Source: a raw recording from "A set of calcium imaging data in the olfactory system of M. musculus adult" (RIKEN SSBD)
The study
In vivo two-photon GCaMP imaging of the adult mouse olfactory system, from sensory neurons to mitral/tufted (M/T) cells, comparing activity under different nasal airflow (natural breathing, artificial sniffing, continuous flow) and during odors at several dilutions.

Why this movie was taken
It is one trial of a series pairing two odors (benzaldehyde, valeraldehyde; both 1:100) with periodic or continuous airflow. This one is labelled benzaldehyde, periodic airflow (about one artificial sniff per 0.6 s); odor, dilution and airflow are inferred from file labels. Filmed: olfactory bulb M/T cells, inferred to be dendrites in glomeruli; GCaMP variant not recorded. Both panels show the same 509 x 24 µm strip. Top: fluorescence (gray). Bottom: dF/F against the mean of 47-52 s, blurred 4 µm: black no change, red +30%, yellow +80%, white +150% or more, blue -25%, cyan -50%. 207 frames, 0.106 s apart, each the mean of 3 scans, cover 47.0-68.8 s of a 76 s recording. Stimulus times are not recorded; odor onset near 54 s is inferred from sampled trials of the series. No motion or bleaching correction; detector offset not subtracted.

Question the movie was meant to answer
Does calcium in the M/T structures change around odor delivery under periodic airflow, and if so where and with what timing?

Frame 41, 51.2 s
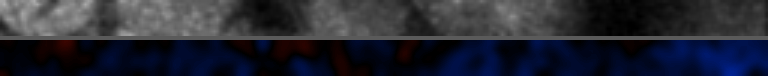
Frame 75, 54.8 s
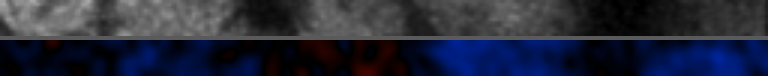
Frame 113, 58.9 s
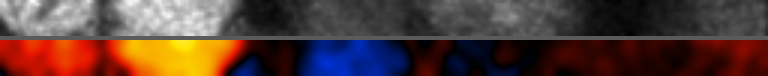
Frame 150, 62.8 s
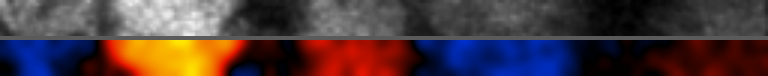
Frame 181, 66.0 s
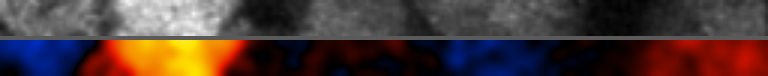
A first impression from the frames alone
Depression during benzaldehyde is followed by a sharp rebound, and reportedly becomes pulsed excitation in continuous airflow. Seen: the third tuft is already partly below its mean at 55.0–55.7 s, when the first two tufts are rising, stays low in sampled frames to 60.7 s, and is well above its mean at 61.3 s. My notes report the same odor exciting it in pulses under continuous flow. Inference: airflow may decide the sign of the odor response. If odor antagonises airflow-driven sensory firing, both the depression and the flow dependence would follow without lateral inhibition. Inhibition with post-inhibitory rebound also fits.

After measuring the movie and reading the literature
Airflow pattern may flip a glomerulus's odor response
In one mouse, one cluster of smell-relay dendrites dimmed slightly during benzaldehyde in 2 of 2 trials with pulsed nasal air but brightened in pulses in the only steady-air trial, and was brighter than before just after the odor in all 3; why is untested.

What would decide this could not be run: there is one benzaldehyde trial under continuous airflow, no blank-odor trial, no flow trace and no sensory-axon or receptor-block data. Cause is therefore untested, and everything below concerns one tuft in one strip.

The third tuft, presumably M/T dendrites in one glomerulus, is rhythmically active before odor whenever air is pulsed. In 2 of 2 such benzaldehyde trials it sinks by 10-15% at 56-58 s and then rises about 30% above baseline as the odor ends. The step at offset in the main movie is +0.33 against a pre-odor maximum of 0.08. The dip is gentle and late, passing threshold 1.0-1.3 s after T1 under the same filter. Pulses are not lost; they keep their size on deeper troughs and arrive about 60 ms earlier against T5.

In the 1 of 1 continuous trial, T3 is quiet before odor and then pulses with peaks near +50%. It is the same structure (correlation 0.947), and signs survive background subtraction, ROI and baseline changes. Three-scan averaging and cropping cannot reverse a mean lasting seconds. Valeraldehyde depresses T3 in 3 of 3 trials, under both airflows, so airflow does not set the sign generally.

Two findings cut against my own first reading. Pulse phase is similar across airflows only against T5; against T1, T2 and T4 it differs by roughly 45-115 degrees. And the continuous trial has no step at odor offset (-0.02), so its late elevation, +0.34, may simply be fading excitation. Post-inhibitory rebound is thus less excluded than I first wrote. It remains disfavoured because 2 of 2 periodic valeraldehyde trials show equal or stronger depression but return only to about baseline.

Pure antagonism of airflow-driven firing fits periodic valeraldehyde, whose rhythm collapses. It does not suffice for benzaldehyde, which must also excite. I favour mixed excitation and suppression on an airflow-set background, at about 40%. An airflow change caused by odor delivery is a serious rival: T5 shows an onset transient in both continuous trials and larger pulses after odor in 4 of 4 periodic trials.

The nearest paper opened, PMC3027679, already shows airflow-driven M/T activity and flow-dependent odor patterns in rats. Suppression visible only above a raised baseline is also known (PMC6597857). What is left is a sign change for one odor in one tuft, two trials against one. The probable source paper was unreadable and may plot it. Next: repeat benzaldehyde and blanks under both airflows while imaging axons in this glomerulus.

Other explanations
1. Odor antagonises airflow-driven sensory firing (first reader), about 15% as sole cause. For: in 2 of 2 periodic valeraldehyde trials the T3 rhythm falls from 0.10-0.12 to 0.03-0.04. Against: benzaldehyde leaves the rhythm intact in 2 of 2 periodic trials and excites in 1 of 1 continuous trial, so it must also excite. Partial agonism would fit the odor period, but not an overshoot. Needs axon imaging; not runnable.
2. Post-inhibitory rebound, about 15%, raised from my first draft. For: a sharp step at offset in the 2 depressed benzaldehyde trials, none in excited Bz_9; Val_14 also overshoots after depression. Against: 2 of 2 periodic valeraldehyde trials have equal or stronger depression but return only to about baseline (-0.02, -0.04), though that is another odor; Bz_9 is elevated without preceding depression.
3. Odor delivery changes nasal flow or pressure, about 18% as main cause. For: T5 has an onset transient in 2 of 2 continuous trials and the odor period is pulsed there; T5 pulses grow after odor in 4 of 4 periodic trials. Against: T3 differs between odors under the same airflow label. Needs a blank trial; none exists here.
4. Trial variation or state drift, about 10%. For: single continuous trial. Against: two periodic repeats agree.
5. Motion, focus, bleaching, averaging or display, about 2%.

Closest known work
NEAREST OPENED: PMC3027679, rat M/T units under imposed nasal airflow. Same: airflow drives ongoing activity in 12 of 45 cells, and odor-response patterns, including excitatory and suppressive synchronised ones, change with flow rate. Differs: flow rate varied rather than periodic against continuous; units, not calcium; no offset elevation in the passages read. LEFT AS NEW: one T3 with opposite mean sign for one odor between pulsed and steady air (2 against 1 trials).
- PMC8059884 (opened): odor-evoked suppression in MT tufts, nearly always matched by reduced glutamate; it lists receptor-level inhibition and inhibition of external tufted drive. No periodic/continuous comparison in the passages read.
- PMC6597857 (opened): suppression is visible only when baseline activity is high enough; small transients just after odor put down to incomplete odor clearance.
- PMC13116878 (opened): basal glomerular activity partly airflow-driven, allowing graded decreases.
- PMC7335155 (opened): antagonism between odors, not between odor and airflow.
- PMC3610170 (opened): apparent offset responses can follow sniff bursts.
- PMC6367436 (abstract only): sparse lateral inhibition.

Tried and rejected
- Motion, repeated frames, saturation: none that could explain the effect.
- Averaging and projection: each frame is the mean of 3 scans (0.106 s), shorter than the 0.6 s cycle; this blurs timing and shrinks peaks but cannot reverse a multi-second mean. Averaging over the ROI hides a right-edge sub-strip that rises. The 47.0-68.8 s excerpt hides the full return to baseline.
- Background: subtracting the dark region or gap deepens the dips and keeps all signs.
- Baseline window: no effect on signs.
- Different structure in Bz_9: rejected, patch correlation 0.947.
- Loss of airflow pulses as the dip: true for periodic valeraldehyde, false for benzaldehyde.
- Shared pulse phase across airflows: my own claim, failed against T1, T2 and T4.
- Rebound independent of depression: weakened, since Bz_9 has no step at offset.
- Airflow flips sign for both odors: rejected, valeraldehyde depressed in 3 of 3.
- Ten searches found no published odor-by-airflow sign change.

